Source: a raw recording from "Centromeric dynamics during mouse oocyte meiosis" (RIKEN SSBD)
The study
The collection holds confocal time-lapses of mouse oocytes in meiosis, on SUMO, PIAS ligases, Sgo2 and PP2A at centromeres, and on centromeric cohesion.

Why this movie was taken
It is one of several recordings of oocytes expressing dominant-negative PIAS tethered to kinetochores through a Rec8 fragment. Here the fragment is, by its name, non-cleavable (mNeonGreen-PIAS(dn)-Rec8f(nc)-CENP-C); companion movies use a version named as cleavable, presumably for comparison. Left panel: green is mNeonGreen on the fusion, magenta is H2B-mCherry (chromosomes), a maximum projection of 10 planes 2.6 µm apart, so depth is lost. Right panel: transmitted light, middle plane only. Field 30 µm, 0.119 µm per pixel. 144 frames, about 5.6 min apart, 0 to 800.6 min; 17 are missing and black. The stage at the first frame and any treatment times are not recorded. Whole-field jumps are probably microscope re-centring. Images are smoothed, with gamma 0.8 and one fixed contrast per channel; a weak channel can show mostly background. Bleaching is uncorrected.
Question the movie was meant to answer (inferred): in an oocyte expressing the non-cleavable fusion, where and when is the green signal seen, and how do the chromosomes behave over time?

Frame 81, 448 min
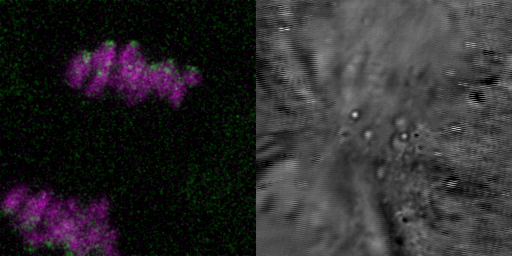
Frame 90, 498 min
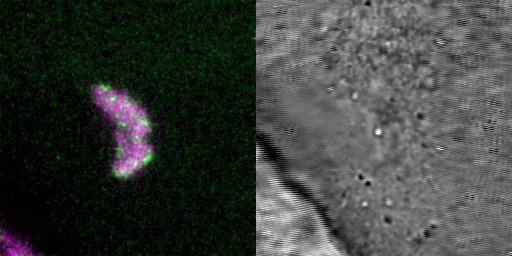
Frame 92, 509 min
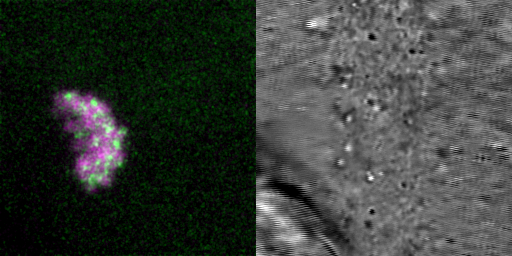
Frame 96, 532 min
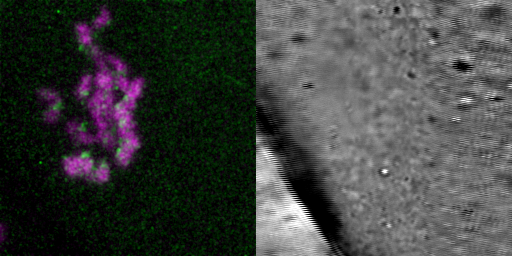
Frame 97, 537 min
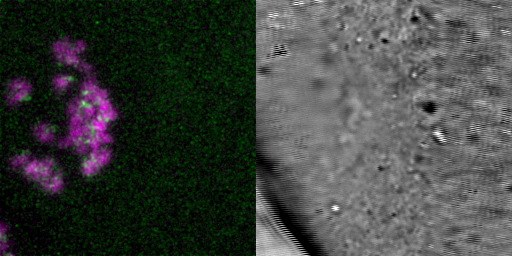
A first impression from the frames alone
The fusion reloads onto chromosomes after anaphase I, then leaves within about two frames as they disperse. Seen: foci and chromosome-wide mNeonGreen rise to a maximum at 504-509 min (notes: more than threefold relative to H2B-mCherry against late metaphase I), then nearly halve between 515 and 526 min as the mass opens. Crowding should concentrate both markers, so it does not explain the ratio. Notes record the same pulse in companion oocytes with the cleavable linker, so it is not a linker effect. Inference: chromatin or centromere affinity of the CENP-C part may rise when CDK1 is low and fall when CDK1 returns, so the dose of PIAS(dn) on chromosomes would be cell-cycle dependent, which matters for interpreting the tool.

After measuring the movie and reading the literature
PIAS fusion briefly floods chromosomes after anaphase I
In four of five mouse egg cells filmed through the first meiotic division, an engineered PIAS protein meant for centromeres temporarily coated the whole chromosome mass after the division and came off again as the chromosomes spread; the cause is untested.

What is untested comes first: CDK1 was not measured or altered, no fragment-only or neutral-protein control was filmed, and only projected, display-scaled images exist. The pulse is seen; its cause is not.

When the homologues separate in this oocyte, the green fusion gains on the retained chromosomes, spreads over the whole compact mass with foci within it, peaks about an hour later and drops as the mass opens. Relative to H2B it goes from 0.22 in late metaphase I to 0.71 at frames 90-93 and back to 0.23. The steepest loss, 44%, takes two frames; a weaker tail lasts about six more.

Could projection or crowding make this? Not mainly. Frames with equally bright H2B outside the pulse stay low in all three movies where they exist, and overlaying metaphase images threefold barely changes the ratio. Clipping and background shifts inflate the fold slightly; green without any background subtraction still rises 1.9 to 4.2 times. Total green rises although half the chromosomes have left.

It appears in 4 of 5 oocytes seen to divide: three with the non-cleavable linker and one of two with the cleavable one. In the fifth, the retained set was cut by the frame edge and no clear rise was seen. One oocyte that never divided shows none. These counts tie the pulse to the post-anaphase state, but are too few to exclude a linker effect on its size.

A cell-cycle change in chromatin affinity is the most economical account, helped by a similar early signal after nuclear envelope breakdown. The reader's CENP-C version is not favoured. The gain is mainly along whole chromosomes; foci excess relative to H2B hardly changes in two of four oocytes, though it rises in L22. In chicken cells CDK1 strengthens CENP-C binding to CENP-A nucleosomes. The PIAS part is a somewhat better candidate: PIAS proteins have a DNA-binding domain (established knowledge), and PIAS is reported to be needed after anaphase I in these oocytes. Trapping in a compact mass remains open.

The nearest paper opened, PMC12436617, reports the requirement for PIAS, not this pulse, in the passages read. The probable source, Ding et al. 2018, could not be opened and may already show it. What may be useful is practical: if the linker named as cleavable is cut, green PIAS(dn) should lose its tether, yet green returned to chromosomes in one of two such oocytes. Uncut or newly made fusion could explain that too. A fragment-only control and raw 3D sums would decide.

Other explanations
1. Crowding or projection as sole cause: about 4%. Against: equal-H2B frames (3 of 3 testable movies) and overlay simulation (4 of 4) do not reproduce it. The simulation works on 2D images, not 3D stacks.
2. Depth, focus or red bleaching: about 3%. Against: reversible within minutes, repeated. Different scattering of green and red is not excluded as a minor part.
3. Clipping of weak green or falling ring background exaggerates the fold: true but small (3.85x to 3.3x; unsubtracted green still 1.9-4.2x).
4. CENP-C part gains centromere affinity at low CDK1 (the reader's version): about 20%. For: foci brighten 1.4-2.6x in absolute units, and in L22 foci excess/H2B rises 0.43 to 0.78. Against: in L15 foci excess/H2B is flat (0.58 to 0.60), gain mainly diffuse, opposite sign in chicken cells.
5. PIAS part follows native post-anaphase PIAS/SUMO behaviour: about 40%. For: the pathway and PIAS are reported to be needed after anaphase I. Against: no fragment control; recalled native enrichment is near centromeres, whereas this gain is chromosome-wide.
6. New translation or larger cytoplasmic pool: about 5%. Against: in main, cytoplasmic green rises later while chromosome green stays low.
7. Non-specific trapping in the compact telophase mass: about 20%. It fits release on dispersal and the chromosome-wide pattern; needs a neutral control.

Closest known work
Nearest paper opened: PMC12436617 (passages), which states that the SUMO pathway and PIAS are required for pericentromeric cohesin maintenance after anaphase I in mouse oocytes and that CDK1 may recede only partially between divisions. Same cell and window; left as new is the transient chromosome-wide rise of a tethered PIAS(dn) fusion and its fall at dispersal.
Ding et al. 2018 (no PMC id found, not opened): probable source; may already contain it.
PMC8942963 (passages): CDK1-dependent CENP-C binding to CENP-A, chicken cells; opposite sign to the reader's idea.
PMC8629431 (passages): mouse oocytes with eGFP-CENP-C as marker; no such pulse in the passages read.
PMC4268692 (passages): C. elegans embryo chromatin SUMO rises in metaphase and falls in anaphase; also cell-cycle timed, but opposite phase.

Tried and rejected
- Crowding: tested with equal-H2B frames, overlay simulation and the polar-body mass; not the main cause. L15 had no equal-H2B frames.
- Black-level clipping and ring-background shifts: lower the fold modestly.
- Summed green: rises 2.5x, 1.3x, 1.4x, 2.7x in main, 0628 L13, L15, L22, though half the chromosomes left.
- Polar-body set pulse: frame 90 reads 0.22 against 0.69 for the retained set, but it is cut by the edge; not used.
- Linker effect: numbers too small (two clear non-cleavable companions, one clear cleavable).
- Against the reading: L55 shows no clear pulse; foci excess relative to H2B is nearly flat in main and L15.

